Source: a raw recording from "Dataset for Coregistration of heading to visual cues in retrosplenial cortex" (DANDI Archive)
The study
The authors image calcium activity in retrosplenial cortex, in local neurons or incoming axons, of awake head-fixed mice inside a motor-turned, air-floated circular chamber with visual cues on its wall. The mouse walks along with the floor, so its heading relative to the cues changes while its head stays still. The study asks how this region aligns the sense of heading with visual landmarks.

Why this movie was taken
It is one of many recordings, from a session in which wall cues were swapped between recordings, and was not chosen for what it shows. Male mouse SKKS088 expresses GCaMP6s in excitatory neurons (Slc17a7-Cre); cell bodies and neuropil are imaged by two-photon at 920 nm, brighter when a neuron fires. One grey panel, 2.18 µm per pixel, about 830 µm across. The excerpt is 180 frames over 53.7 s, about 0.3 s apart, each averaging 3 raw frames, with 2x2 binning, light smoothing and fixed contrast; motion and bleaching are uncorrected. The chamber is still until 3.8 s, then turns from 3.9 s to the end at about 20 degrees/s, completing turns at 21.8 and 39.4 s. Heading starts near -4 degrees. Cue arrangement and lighting are not recorded. The view may be rotated or mirrored.

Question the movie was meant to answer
Does fluorescence of individual cells vary with chamber movement or heading, and is any pattern repeated across turns?

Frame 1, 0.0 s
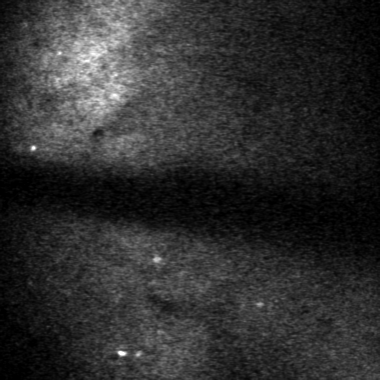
The tissue is retrosplenial cortex, where excitatory neurons combine visual input with heading and self-motion signals arriving from thalamus, visual areas and the hippocampal formation. When one of these neurons fires, calcium enters through voltage-gated channels and binds GCaMP6s, which brightens over a few hundred milliseconds and fades over a second or more, so a burst outlasts the spikes that caused it. In other recordings, a minority of retrosplenial neurons, 12% in one mouse study, fire over a limited range of headings (PMC10932540); here, steady turning at about 20 degrees/s will test whether any cell brightens with movement itself or returns at the same heading on each lap.

For now the chamber is still, heading near -4 degrees, and the population looks mostly quiet. Labelled neuropil, the mesh of dendrites and axons, gives a diffuse glow, strongest in one patch, probably because labelling, depth or optical access is uneven. Only a few compact spots stand out, including a close pair in the tissue across the dark band; they could be firing neurons or cells bright at rest, and one frame cannot separate these. The band, roughly 120–165 µm wide, is probably a large surface vessel, perhaps the midline sinus, whose blood carries no GCaMP and absorbs light. The small dark hole near it is probably a smaller vessel.

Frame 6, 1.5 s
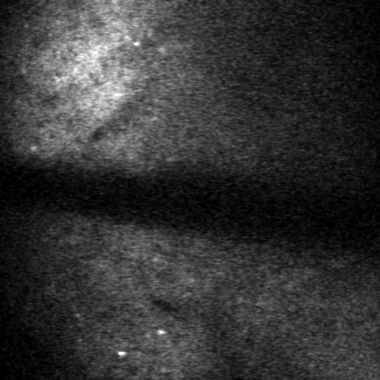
With the chamber still, a few retrosplenial neurons fire at different times while their neighbours fall silent, so the sparse spots of the first frame were mostly active cells rather than permanently bright ones. The cell beside the vessel edge fades sharply by 0.6 s. Across the band, two isolated cells and the dimmer member of the close pair fade into the neuropil over about a second, as GCaMP6s would when spiking stops and calcium is pumped out. Its bright partner stays bright, which fits continued firing or high resting fluorescence.

Meanwhile another neuron near that pair appears by 0.3 s and is brightest at 1.5 s, and one in the strongly labelled patch appears around 0.9 s and brightens. Slight focus shifts may contribute, but opposite changes in nearby cells favour real activity. Because heading has not changed, this turnover probably reflects spontaneous or behaviour-related input, a baseline against which any rotation response must be judged.

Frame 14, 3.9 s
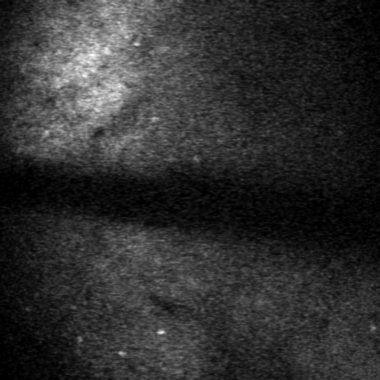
Retrosplenial neurons keep taking brief turns at firing, and nearly all of this happens before the chamber moves, so it extends the stationary baseline. Beside the vessel band, one neuron brightens by about 2.7 s, peaks near 3.0 s and is fading by 3.6 s, probably after a short burst. Another, far along the tissue across the band, appears by 2.4 s and remains faintly visible, while a third, in the tissue above the vessel, becomes clearer from about 3.3 s. The cell at the margin of the strong neuropil patch peaks around 2.7 s, and a neighbour inside the patch flashes at 3.0–3.3 s.

Cells active earlier are recovering. Of the two bright neurons across the band, the one farther from the small vessel dims over roughly two seconds, as expected when spiking slows and calcium clears from GCaMP6s. The nearer one remains bright, so continued firing and high resting fluorescence are both still possible.

Neuropil swells by about 12–16% across the whole field, peaking near 2.7 s, and falls back by 3.9 s. Tissue on both sides of the vessel takes part and stays in place meanwhile, so a brief shared input, perhaps from arousal or a movement of the mouse, is the likelier cause. Rotation is only beginning at 3.9 s, too late to explain these changes.

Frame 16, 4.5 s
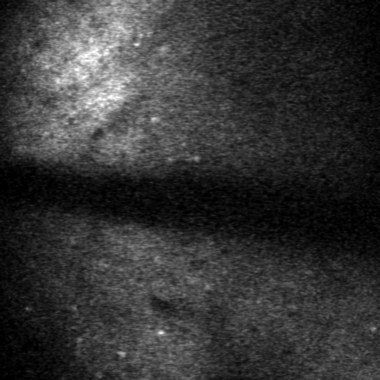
The first 0.6 s of turning, about 10 degrees, brings a broad but shallow response: neuropil on both sides of the vessel brightens by roughly 7–12% by 4.5 s, while individual retrosplenial neurons change only modestly. A neuron at the vessel edge becomes visible by 4.2 s beside one already faintly lit, and the cell in the tissue above them is clearer by 4.5 s. Across the band, the persistently bright neuron stays bright.

Neuropil pools calcium from many dendrites and axons, so this fits an input shared across the area. Vestibular or visual motion signals are candidates: in head-fixed mice rotated passively, most retrosplenial neurons tuned to head-turning speed still respond in the dark (PMC8823706). Locomotion or arousal would serve as well, since the mouse must adjust its posture when the floor starts to move.

The tissue shifts by less than half a micrometre here, so displacement is not the explanation. A swell at least as large came at rest around 2.7 s, however, so one onset cannot show that rotation caused this one. The vessel-edge cell and its neighbours need to return on later laps before movement or heading can be credited.

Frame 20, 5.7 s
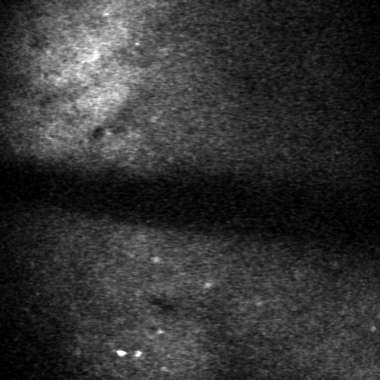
Several retrosplenial neurons fire more strongly as the mouse turns through headings of roughly 9 to 33 degrees, the clearest cellular response since rotation began. Across the band, the neuron that dimmed during the stationary period brightens sharply by 4.8 s and stays very bright. A neighbour about 37 µm away follows, faint at 4.8 s and bright by 5.4 s, perhaps through shared input. Nearer the band, one cell peaks around 5.1 s while another climbs until 5.7 s. A cell beside the small vessel, dark until now, lights up at 4.8 s and then stays visible at about two-thirds of that level.

Other cells go the opposite way. The vessel-edge cells fade, and the cell above them dims after 5.1 s. The persistently bright neuron also dims, which favours slowing activity over fixed resting fluorescence.

The tissue drifts by less than 2 µm over this second, too slowly to create jumps within one or two frames, so the pair's large, staggered rise is probably calcium. Because both its members were also lit at rest, rotation is not required; a heading preference predicts recurrence near 22.3–23.5 s.

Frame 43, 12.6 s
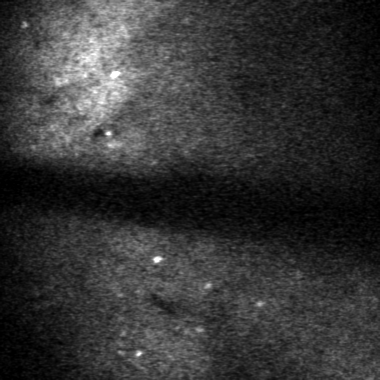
Retrosplenial neurons are recruited in two joint bursts as heading goes from about 33 to 167 degrees. The first starts near 6.9 s. Within about 0.3 s, the neuron nearest the large vessel across the band, a strong-patch neuron and the vessel-edge neuron all jump, the last being very bright at 7.2–9.0 s (62–98 degrees) and fading over the next two to three seconds. The patch neuron is bright only until 8.1 s, then returns from 10.8 s and is very bright at 12.6 s.

The second burst comes at 10.5–10.8 s, when that patch neuron, the cell beside the small vessel, the one nearest the large vessel and the later-starting member of the pair brighten together. The pair, both bright until about 8 s, now separates: the first member keeps fading to background. Two other cells across the band are strong around 10.2–11.1 s.

Each burst begins with a brief 2–3 µm tissue displacement, probably a step or postural adjustment. The tissue is back within a second while the cells stay bright, so real firing, perhaps driven by the movement or arousal, explains more than focus does. If heading drives them, the vessel-edge neuron should return near 25–27 s and the patch neuron near 24.7–26 and after 28.4 s.

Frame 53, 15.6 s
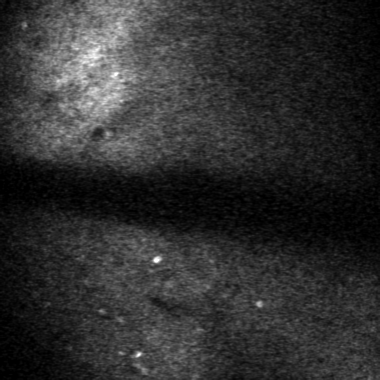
Retrosplenial activity thins out as heading moves from about 167 to 230 degrees, with several cells recovering from earlier bursts. The neuron in the strong neuropil patch stays very bright through 15.3 s and only begins to dim at 15.6 s. Its present bright period has run from about 133 degrees, so heading tuning predicts strong firing at about 28.4–33 s.

The neuron beside the small vessel fades earlier, gradually between 13.2 and 15.0 s, as slower firing and calcium clearance from GCaMP6s predict.

Activity across the band is mixed. The cell nearest the large vessel stays bright throughout, whereas one neighbour is lost by 14.7 s and a more distant one lights up from about 14.1 s. Because they diverge under the same rotation, movement alone is not driving them uniformly. The later-starting pair member dims at 13.2–13.5 s, partly recovers at 13.8 s and is very bright at 14.4 s. That recovery and the distant cell's onset follow a brief 3 µm tissue displacement at 13.8 s, so a movement of the mouse may have recruited both.

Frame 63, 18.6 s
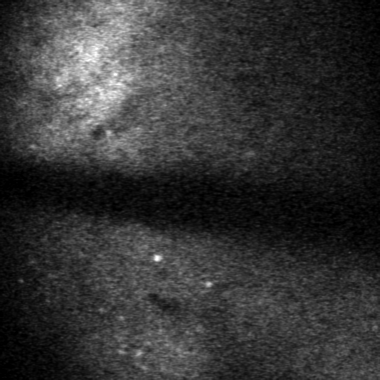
Retrosplenial firing thins further as heading moves from about 230 to 292 degrees, then partly recovers at the end. Across the vessel band, the isolated neuron farthest along the tissue fades from 16.2 s into the neuropil by about 17.7 s, and the bright cell farthest from the band dims more gradually. The strong-patch neuron also sinks over about two seconds, nearly gone by 17.7 s. The tissue holds still meanwhile, so slower spiking and calcium clearance are the likely causes.

The neuron nearest the large vessel dips at 16.5 s, partly recovers, is weak at 17.7–18.0 s, then brightens sharply by 18.6 s. A neighbour about 125 µm away rises alongside it, faint at 18.0 s and clear at 18.6 s, perhaps through shared input, and the strong-patch neuron faintly reappears. If heading drives this rise, it should recur near 36 s.

A rival cause is the animal's own movement. The tissue jumps by 2–3 µm in this last frame, as it did before the joint rises near 6.9 and 10.5 s, so the mouse probably stepped or shifted posture again.

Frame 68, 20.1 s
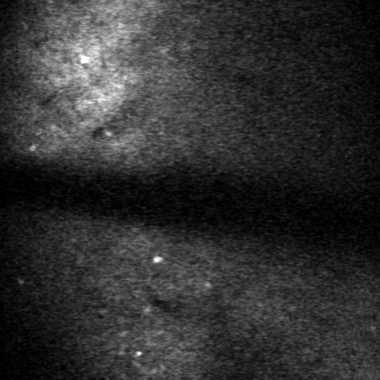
Retrosplenial firing rebounds as heading moves from about 292 to 323 degrees, and different neurons join in turn rather than all at once. The cell nearest the large vessel stays very bright, but the neighbour that rose with it fades by 18.9–19.2 s and recovers only weakly, so the shared input suggested earlier was at most brief. Farther from the band, the later-starting pair member brightens sharply at 18.9 s and stays lit, which fits continued spiking; its partner remains dark.

Across the vessel, a neuron in the strong neuropil patch stands out by 19.5 s and is clearest at 20.1 s. It lies about 75 µm from the patch neuron active earlier, which stays faint, so this is a different cell and says nothing about that neuron's tuning. The vessel-edge neuron that burst near 62–98 degrees emerges again from 19.8 s, now more weakly and at another heading, which argues against a single narrow preference. Heading-driven activity should recur near 36–37.7 s.

The cell beside the small vessel stays moderately bright. The tissue is steady after 18.9 s, so the later onsets are probably real calcium entry.

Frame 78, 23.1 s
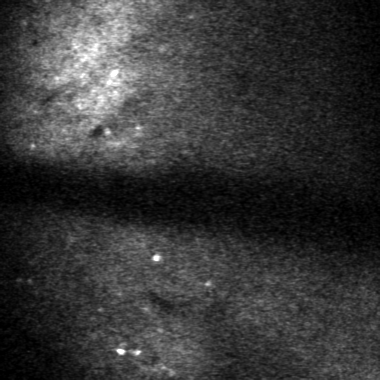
The mouse passes through its starting heading into a second lap, about 323 to 24 degrees, and one retrosplenial neuron gives the first convincing repeat. Across the band, the pair's first member, barely visible at 20.7 s, rises abruptly at 21.6 s and is very bright by 22.2 s (353 to 6 degrees). That brackets the heading at which it was bright at rest, and it overlaps its first-lap period, which began near 14 degrees once turning was under way. Its neighbour about 37 µm away, active at 20.1 s, dims and brightens again from 22.8 s, near 18 degrees; on lap one it rose at 14–26 degrees. The neighbour has fired at several other headings, so its tuning is probably broad or mixed.

The patch neuron of 20.1 s fades by about 21.3 s, as the vessel-edge neuron peaks weakly and declines. By 23.1 s the earlier strong-patch neuron with a spot beside it, and a cell beyond the small vessel, appear, while the cell nearest the large vessel rebrightens and neuropil swells by about 10%. This joint rise follows the largest tissue displacement so far, about 4 µm at 22.8 s. Movement of the mouse could therefore have helped recruit the neighbour too; the first member rose before it.

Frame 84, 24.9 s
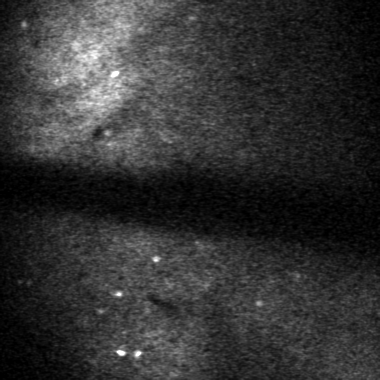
The pair across the band gives the best lap-to-lap match so far. Both neurons stay bright as heading goes from about 24 to 61 degrees, as they did over these headings on the first lap. That supports heading or cue-related drive, though two laps cannot exclude chance, and the second cell's activity elsewhere still argues for broad tuning.

The strong-patch neuron fits less simply: one of the two adjacent spots merges into the neuropil by about 23.7 s, while the other, which occupies the position of the cell active at 56–81 and 133–236 degrees on lap one, stays very bright. It is therefore firing well before its first-lap headings, so heading alone does not explain it.

Across the band, one neuron is weak from 23.4 s and brightens sharply by 24.6 s, another flashes near 24.0 s and fades, and a third, farther along, emerges more gradually, while the cell nearest the large vessel dims late. The cells beside and beyond the small vessel also weaken. These opposing changes suggest neuron-specific input rather than one shared movement signal.

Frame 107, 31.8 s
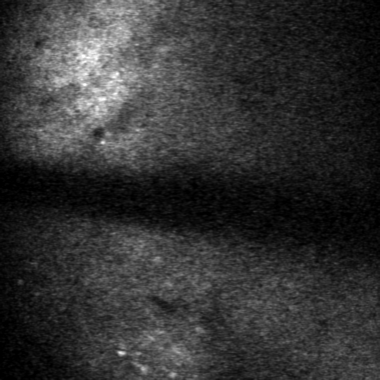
Retrosplenial firing becomes sparser as heading goes from about 61 to 201 degrees, and first-lap predictions meet mixed success. The strong-patch neuron stays very bright to nearly 28 s, dips at 28.2 s, recovers until 30.0 s and then weakens, so it covers its first-lap headings only in part and also fires between them. No vessel-edge burst appears at 25–27 s, where it fired at 62–104 degrees on lap one; that neuron only glimmers near 29 s. Narrow heading tuning therefore explains neither cell well.

The pair across the band separates: the second member fades by 27.3 s, while the first stays bright through about 31 s, past the heading where it had fallen silent on lap one. Its onset matched more closely than its end. The cell nearest the large vessel dims, flickers back at 29.1 s and is faint near 171–201 degrees, where it was bright before.

The cell beside the small vessel peaks at 29.4 s, then fades as a spot about 22 µm away appears by 31.8 s. The tissue is steady as they change, so they are probably two neurons taking turns. Behavioural state or slow drift in activity could explain the poor repeats.

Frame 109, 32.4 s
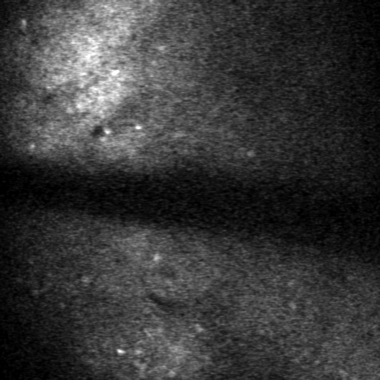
Several retrosplenial neurons rise together as heading goes from about 201 to 214 degrees, just as the tissue makes a brief displacement of about 3.5 µm, so the mouse has probably stepped or shifted posture. The cell beside the small vessel recovers over two frames. A neuron about 65 µm away climbs from barely visible to very bright, and the cell nearest the large vessel across the band returns at 32.4 s. The pair's second member brightens too, while the first stays moderately bright.

Movement and firing are hard to separate within 0.6 s. Neuropil brightens by a few percent without losing its texture, which fits shared input accompanying the movement better than a simple change of focus. The spot about 22 µm from the small-vessel cell dims only partly as that cell recovers, so they need not be one structure sliding in and out of the imaging plane.

The strong-patch neuron dips at 32.1 s and is clear at 32.4 s, faster than GCaMP6s normally decays. That dip is probably movement within the frame, and the cell's return near the end of its predicted range is weak evidence for tuning.

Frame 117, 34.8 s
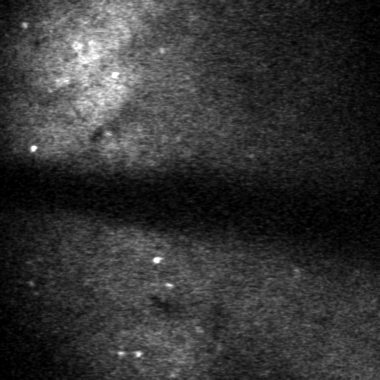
Retrosplenial activity passes from one set of neurons to another as heading goes from about 214 to 264 degrees. The cell nearest the large vessel across the band brightens by 32.7 s and stays very bright, joined by a neighbour about 60 µm away from 33.0 s. Both outlast the brief tissue displacement of 32.1–32.4 s by seconds, so their rise is real calcium. On lap one the first was also bright over much of this range, but dipped near 249 degrees, so the repeat is partial. Farther out, the pair's second member jumps to very bright at 33.0 s as its partner dims by 33.6–33.9 s, so they are again separable. It fired at 192–255 degrees on lap one as well, in addition to its activity near the starting heading, so any preference is broad or double.

The vessel-edge neuron stays faint until 33.6 s, then jumps to very bright by 33.9 s and holds, immediately after another displacement of about 2 µm; its first-lap burst also followed one. The two cells near the small vessel fade over about a second, as calcium clearance predicts. The strong-patch neuron remains bright to 264 degrees, somewhat past its first-lap limit near 236, further weakening that tuning.

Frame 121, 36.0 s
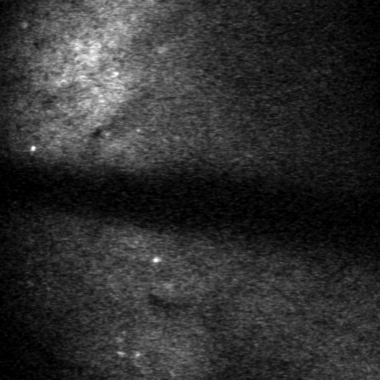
Retrosplenial firing thins again as heading goes from about 264 to 289 degrees, echoing the sparse activity at these headings on lap one. The strong-patch neuron weakens from 35.4 s and leaves only a small spot at 36.0 s, while the cell about 60 µm from the one nearest the large vessel fades as well. Decline over about a second suits calcium clearing from GCaMP6s after spiking slows. Neuropil dims by several percent on both sides at the same time and the tissue makes no sudden movement, so a general fall in input, rather than focus, probably lies behind this widespread dimming.

The cell nearest the large vessel dims only modestly, whereas it was weak here on lap one, so its repeat remains partial. The vessel-edge neuron also stays bright, though slowly declining, at headings where it was dark on lap one; heading alone does not explain it. In the pair farther out, the brighter member declines until it roughly matches its partner.

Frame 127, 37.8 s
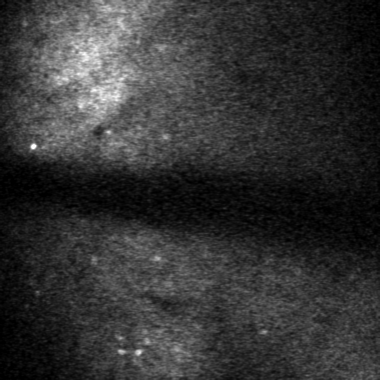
Retrosplenial firing stays sparse as heading goes from about 289 to 326 degrees, then partly rebounds. The vessel-edge neuron dims over about 1.5 s, as expected when spiking slows and calcium clears, then jumps to very bright by 37.8 s, suggesting a new burst. It also emerged near 317 degrees on lap one, though far more weakly, so this is at most a partial repeat, and its earlier firing this lap shows heading is not its only drive.

Two predictions fail. The cell nearest the large vessel fades steadily instead of firing strongly as it did here before, and the patch neuron that flared at 310–323 degrees on lap one stays dark; the other strong-patch neuron is lost by 36.3 s.

In the pair farther out, the second member nearly vanishes at 37.2 s, then both are brighter by 37.8 s. Fainter spots around them and one far along the tissue also appear. This rebound coincides with a tissue displacement of about 3 µm at 37.5–37.8 s, as did earlier joint rises, so movement or arousal of the mouse may be recruiting these cells.

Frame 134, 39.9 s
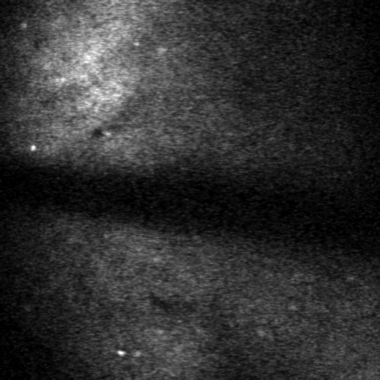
Retrosplenial firing narrows to a few neurons as the mouse completes its second lap, heading about 326 to 10 degrees, and the pair across the band repeats its earlier hand-over. The first member climbs to very bright by 38.4 s and stays bright, while its partner, initially the brighter, peaks near 38.1 s and dims from about 38.7 s. A similar exchange occurred near 20–22 s, one lap earlier. This supports some heading or cue-related drive on the first member, although it was already active here at 326 degrees and was barely visible there before.

The vessel-edge neuron stays very bright until about 38.7 s and then declines gradually, suggesting calcium clearance after its burst; the tissue is steady, so the brightness that outlasted the displacement of 37.5–37.8 s reflects real firing. The cell nearest the large vessel fades into the neuropil, and the faint spots around the pair disappear within about 0.6 s. Few cells therefore share the starting heading as a preferred direction.

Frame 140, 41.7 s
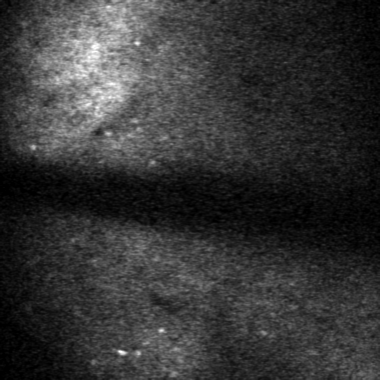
Retrosplenial firing only partly repeats its earlier pattern as heading goes from about 10 to 45 degrees. In the pair across the band, the first member stays bright, dipping until 41.4 s and recovering by 41.7 s, as expected if heading or cues help drive it. Its partner remains visible but much weaker, whereas both were bright over much of this range on earlier laps.

The neuron at the margin of the strong neuropil patch brightens by 40.2 s and stays bright. It is the cell that fired from about 1 to 6 s, at rest and up to roughly 33 degrees, and lies about 80 µm from the patch neuron that persisted at 23–27 s. Its headings overlap those of lap one, but it stayed dark here on lap two. About 70 µm from the pair's weaker member, the neuron that was bright through the stationary period flickers, then brightens clearly from 41.4 s, probably as calcium enters.

The vessel-edge neuron fades over about 1.5 s, consistent with calcium clearing after its burst. Faint spots near the small vessel and large-vessel edge appear at 41.7 s, just after a 2 µm tissue displacement, so a movement of the mouse may have recruited them.

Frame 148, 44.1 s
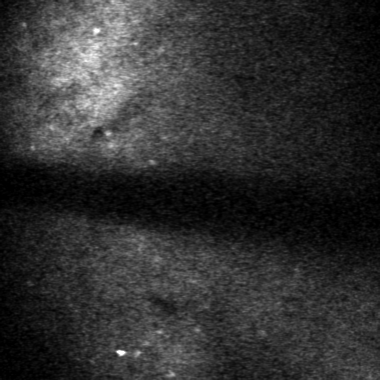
Retrosplenial firing shifts between neurons as heading goes from about 45 to 95 degrees, and the pair across the band gives its clearest third-lap match. The weaker partner brightens abruptly by 42.0 s, both are bright through about 42.9 s (51–70 degrees), then the partner fades while the first member grows brighter still. Joint firing here overlaps both earlier laps. The first member has now been bright at about 15–95 degrees on all three laps, the strongest sign yet of heading or cue drive, although its broad activity argues against narrow tuning.

In the strong patch, the marginal neuron dims by 42.6–43.5 s as another emerges, very bright from 43.2 s, probably as a burst admits calcium. This cell lies about 100 µm from the patch neuron of laps one and two, which stays faint at headings where it fired strongly before, so that neuron's repeat fails. The neuron about 70 µm from the pair's weaker member weakens.

The cell beside the small vessel peaks around 42.0–42.9 s, then fades while a spot about 27 µm away becomes clearer. This is not the spot that appeared near 31.8 s but the one lit around 11–13 s, so a separate neuron firing is the likelier explanation.

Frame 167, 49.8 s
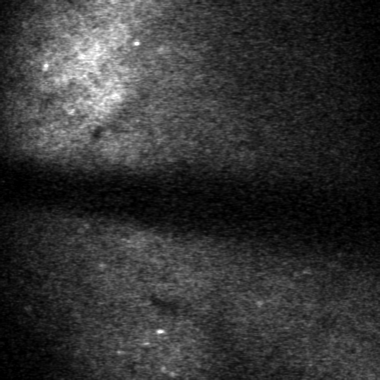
Retrosplenial firing passes to a new set of neurons as heading goes from about 95 to 211 degrees. Across the band, the pair fades in stages: the partner declines from 45.0 s and is lost by 48.0 s, and the first member, still bright at 47 s, is only faint by 49.8 s. On each lap that member has fallen quiet after its long bright period, but at very different headings, about 111, well past 200 and now 180 degrees, so the end of its firing is less repeatable than the start.

Meanwhile the neuron about 70 µm from that partner climbs from 45.9 s and stays very bright from 48.0 s, probably through sustained firing. It was also bright while the chamber was still, so rotation is not required. Another, farther along the tissue, is bright at 46.8–48.0 s and then decays, as calcium clearance predicts.

The patch neuron that fired from 43.2 s fades over several seconds. By 49.8 s two others, well apart, are bright: the marginal one, now near 200 degrees rather than 15–76, and one across the patch. The cell beside the small vessel weakens, revives at 46.2–47.1 s after a small tissue displacement, and then sinks over about three seconds, despite continued turning.

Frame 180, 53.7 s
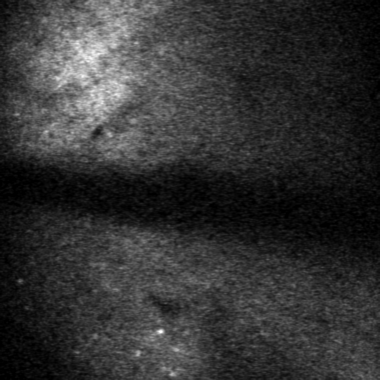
Retrosplenial firing thins in the strong neuropil patch as heading goes from about 211 to 289 degrees, while the neuron across the band that has been very bright since about 48 s keeps firing, dipping near 52.5 s and recovering. Both patch neurons fade, one gradually from 50.4 s and the marginal one mostly between 51.0 and 51.6 s, as calcium clearance predicts. The patch also quietened over overlapping headings on earlier laps, but there a different neuron was fading.

Farther along the tissue across the band, an isolated neuron brightens by 52.5 s, then dims slightly. Near the persistent neuron, the pair's second member revives from 51.6 s and holds while its partner stays dark, and another cell brightens with it. The cell beside the small vessel, dark at 51.3–51.9 s although the chamber was turning, also recovers. The tissue holds steady, so these are probably new firing.

No vessel-edge burst comes near 243 degrees, as it did on lap two. Individual cells clearly vary, but rotation does not drive them together. The pair's first member, dark here as on lap one, is the one cell whose headings repeat broadly; confirming its tuning needs motion-corrected traces and more laps.

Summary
Retrosplenial excitatory neurons combine visual, heading and self-motion signals; spiking admits calcium, which brightens GCaMP6s and then clears over a second or more. Before rotation (0–3.8 s), a few neurons took turns firing, and neuropil swelled by 12–16% near 2.7 s. Movement onset brought a similar, slightly smaller swell (7–12%), and from 4.8 s two cells about 37 µm apart across the large vessel brightened strongly.

During rotation, activity passed among small, changing groups. A strong-patch neuron was bright at 7–8 and 11–16 s and over much of 23–36 s, then fell quiet. The pair's first member was bright early in every lap; its partner came and went. The vessel-edge neuron, bright at 0.0 s, burst at 7.2, 33.9 and 37.8 s. A neuron bright for the first 6 s became very bright again from 48 s to the end. About 14 brief tissue displacements of 1.5–4 µm, probably steps or postural adjustments, punctuated the turning. Neuropil rose by 4–5% on average within about 0.6 s of them, and several cells often brightened together (6.9, 10.5, 18.6, 22.8, 32.4 s) and outlasted the shift.

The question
Partly. Individual cells clearly vary, but firing at rest shows rotation is not required. The best movement candidate is the cell beside the small vessel, dim until 4.5 s and lit for most of the turning, yet it went dark near 51–52 s while the chamber still turned, and there was only one stationary period.

One of 17 cells tested repeats with heading beyond chance: the pair's first member. It is bright at about 15–110 degrees on all three laps, and its profiles correlate between laps (0.68, 0.89 and 0.67; about 0.001 by chance before allowing for the number of cells). It is broad and loose: bright again near -4 degrees at rest, and on lap two it lingered far past 110 degrees. Its partner joins it near 26–70 degrees on each lap, with gaps, but fires at many other headings.

Other cells fail. The strong-patch neuron overlaps itself on laps one and two but is faint on lap three, and the vessel-edge neuron shows no lap-to-lap match. Under three laps and one rotation direction cannot establish tuning.

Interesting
1. The pair's first member looks heading- or cue-related while its neighbour does not reliably, although they often fire together. They could share input yet keep different tuning. I am fairly sure of the repeat and unsure of the cause, since an 18 s rhythm in behaviour would look the same. More laps, both directions, varied speeds and moved cues would separate these.

2. Bursts tend to follow tissue displacements. The vessel-edge neuron's three bursts during turning each began within about 0.6 s of one, at unrelated headings. Movement or arousal is a plausible driver. Focus alone is less likely, because the tissue returns within about a second, cells stay bright for seconds and neuropil texture does not change. The link is moderately convincing, the driver a guess; filming steps, whisking and pupil would test it.

3. The neuron bright from 48 s stays active across more than 100 degrees, far longer than one GCaMP6s decay, and the same cell was bright with the chamber still near -4 degrees. This suggests sustained, state-dependent firing rather than a heading response. Long recordings with the chamber parked at several headings would distinguish them.

